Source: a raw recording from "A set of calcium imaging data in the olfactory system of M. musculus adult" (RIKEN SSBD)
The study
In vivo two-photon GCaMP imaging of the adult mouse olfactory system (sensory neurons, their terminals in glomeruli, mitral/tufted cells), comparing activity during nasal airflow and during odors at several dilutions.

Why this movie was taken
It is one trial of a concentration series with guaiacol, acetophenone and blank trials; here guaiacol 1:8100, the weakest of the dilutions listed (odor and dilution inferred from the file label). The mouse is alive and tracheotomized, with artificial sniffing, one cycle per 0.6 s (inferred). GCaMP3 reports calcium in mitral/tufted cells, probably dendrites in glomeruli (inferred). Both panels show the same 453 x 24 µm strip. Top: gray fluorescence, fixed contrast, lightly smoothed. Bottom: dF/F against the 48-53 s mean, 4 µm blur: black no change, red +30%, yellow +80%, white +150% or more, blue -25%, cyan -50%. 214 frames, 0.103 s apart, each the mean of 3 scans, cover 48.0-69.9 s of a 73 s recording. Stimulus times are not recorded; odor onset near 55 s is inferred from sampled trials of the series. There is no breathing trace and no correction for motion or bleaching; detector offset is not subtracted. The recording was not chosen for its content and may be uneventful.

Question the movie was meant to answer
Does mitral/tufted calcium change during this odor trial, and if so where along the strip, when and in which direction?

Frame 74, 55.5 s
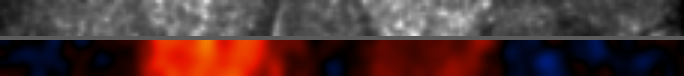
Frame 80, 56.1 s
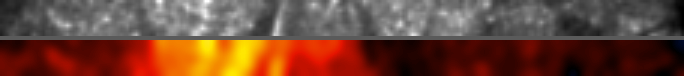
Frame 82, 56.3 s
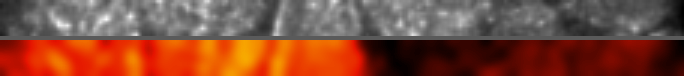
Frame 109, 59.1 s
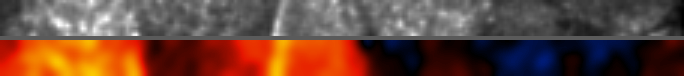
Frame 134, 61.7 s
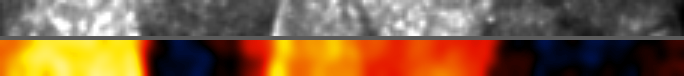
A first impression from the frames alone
A thin border structure behaves as its own unit: early on, highest for long stretches, and quick to lose its excess. Seen: the rim rises at 55.5-55.6 s, before the body of the dim neighbour (56.0 s). From 56.7 to 61.1 s it is a sharply outlined line and often the largest fractional change on that side of the strip. By 62.3 s its excess over the dim neighbour's body is largely gone, while that body is still raised. In the raw view the rim is faint at rest and stands out only during the response. Inference: it may be a single thick dendrite, a juxtaglomerular cell process at the glomerular edge, or a thin slice of another glomerulus. Low resting signal with a large rise fits a quiet cell with strong odor drive. The glomerular edge is where periglomerular and external tufted cells sit (established knowledge), but this marker does not identify the cell.

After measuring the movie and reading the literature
A thin glomerulus edge with its own odor response
In one mouse, a strip about 5 micrometres wide on the border between two odor-processing units of the olfactory bulb brightened in all 14 sniffs tested during acetophenone, while one unit beside it dimmed and the other stayed at or below its resting signal, so it is a separate signal source, but the movies cannot say whether it is one cell's process or a sliver of a third unit.

Mitral/tufted calcium in the bulb is usually read one glomerulus at a time. The first reader noticed a thin bright line on the border of a dim glomerulus and suspected that it acts alone. The line is real and the suspicion holds, but the proof comes from other movies. It rests on one structure in one mouse, one trial per stimulus, and no z-stack or cell label exists to say what it is.

In the main movie (guaiacol 1:8100) the line is a ridge 5-6.6 um wide. It rises at about 55.6 s, half a second before the glomerulus it borders and one frame after the first responder, and half-falls 0.4 s earlier than that glomerulus. It leads and ends sooner in 2 of 2 guaiacol trials. Part of the early rise in the main movie is halo, and the two neighbours together explain 95% of the rim's variance. Taken alone, this movie nearly meets the reader's own criterion for refutation.

Acetophenone separates them. With a fixed mask moved to the same tissue by registration, the rim is above baseline in 14 of 14 sniff-length blocks in two trials. The first responder is below baseline in 14 of 14. The bordering glomerulus is suppressed in 7 of 7 blocks at 1:900 and flat at 1:100. No non-negative, lagged mixture of the two explains any rim variance, and no single other glomerulus explains both trials. Blur from neighbours, motion, offset, saturation, scan averaging and smoothing cannot produce this, though they widen the line.

Some measurements go against a stronger story. The rim is suppressed after odor, with the glomerulus raised, in only 1 of 2 acetophenone trials. The blank is not flat: the rim rises slightly in 7 of 7 blocks. The rim is no quiet element either: its resting signal equals that of the body and follows sniffing nearly in phase with it. Other glomeruli share that phase, so it does not assign the rim.

What is it? In the acetophenone fields, displaced about 7 um along the short axis, a further stretch turns away from the border into the dark septum, about 5 um wide and growing brighter. That favours a thick process (about 0.5), by inference. A sliver of a third glomerulus is nearly as likely (about 0.4).

Nearest in print is PMC3578271, where edge cells share the specificity of their glomerulus; sister cells of mixed sign are known from PMC5890244. What is left is one border structure matching neither neighbour. The likely source paper could not be opened. Practically, a region drawn to include this rim would credit a glomerulus with an acetophenone rise that its body lacks.

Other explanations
1. Sliver of a third glomerulus (about 0.4). For: own odor tuning with kinetics like whole glomeruli here; brightens toward the strip's lower edge. Against: no clear widening in acetophenone trials, smooth texture. Not excluded.

2. Blur or out-of-focus light from the two neighbours (below 0.05). For: R2 0.95 in the main movie; halo in the septum. Against: R2 0.00 in 2 of 2 acetophenone trials. When the septum is allowed as a predictor R2 rises to 0.53 and 0.26, but with weights of 4.8 and 2.4: the septum would have to be dimmer than the rim it supplies, so this is rim light spilling outward. The septum does rise in Acp100 (z 11.6-16.0).

3. Light from a source above or below the plane (part of rival 1): not testable without a z-stack.

4. Motion or focus (below 0.05). For: ridge centroid shifts by 0.1-0.8 px (up to 0.5 um) during odor, though brightening biases it. Against: the same mask elsewhere in the strip gives at most 0.077 and 0.040 in the acetophenone trials, rim 0.267 and 0.126.

5. Offset, saturation or display (below 0.03). At most 0.07% of pixels saturated. Gamma was removed and absolute dF used.

6. Three-scan averaging, smoothing or the 48-70 s excerpt (below 0.03). Averaging and smoothing can hide timing under 0.1 s and widen the rim, but cannot create a rise between regions that fall. The excerpt limits the after-odor comparison.

7. Quiet periglomerular or external tufted cell, the first reader's reason. 'Quiet' is contradicted; cell class is unknown.

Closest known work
Nearest: PMC3578271 (passages read). Juxtaglomerular cells responding to an odor form a narrow shell, about 80% within 20 um of the border of the glomerulus with the same specificity; inhibited cells and inhibited glomerular neuropil are also reported. Same: glomerulus edge in vivo. Differs: somata and bulk dye, and edge cells that match their glomerulus. Left as new: one border structure that does not match either bordering glomerulus for acetophenone.

PMC5890244 (passages read): sister M72 mitral/tufted cells show excitatory or inhibitory responses to most M72 ligands. Same: mixed signs within one glomerular unit. Differs: awake, spikes, no imaging of processes.

PMC6597857 (passages read): sister superficial tufted cells differ in onset and duration under artificial inhalation. Differs: somata, mainly timing.

PMC6397951 (passages read): juxtaglomerular onset latencies are glomerulus-specific and tightly confined. Differs: somata, argues for homogeneity.

PMC8270923 (abstract only): different axon activity within single Xenopus glomeruli. Differs: presynaptic, larval.

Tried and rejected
- Main movie alone: R2 0.95 from neighbours, cannot separate rim from blend.
- Six-region regression with tissue touching the rim: R2 up to 0.98, but contains rim spill and unconstrained signs; not used.
- First rim path jumped into the body in Gua100 and blank; replaced, then checked with a registered fixed mask.
- 'Quiet cell, low resting signal': rejected.
- 'Largest fractional change' against tissue just inside: depends on offset.
- Sign reversal after acetophenone: not general. On registered tissue the rim after odor is -0.025 at 1:100 and +0.007 at 1:900, with body +0.063 and +0.058. The stronger -0.06 at 1:100 includes the newly exposed lower stretch. Reversal in 1 of 2 trials.
- Rim response size depends on the stretch: registered mask +0.195 and +0.076, against +0.28 and +0.15 for the whole visible rim.
- Blank as a pure zero: rim rises slightly (7 of 7 blocks, local contrast z 1.9-3.2) and the right glomerulus responds strongly, so residual odor or flow change is possible.
- Tissue just inside rises slightly in Acp100 (z 1.6-2.6), probably rim spill.
- Resting phase as a membership test: not distinctive.

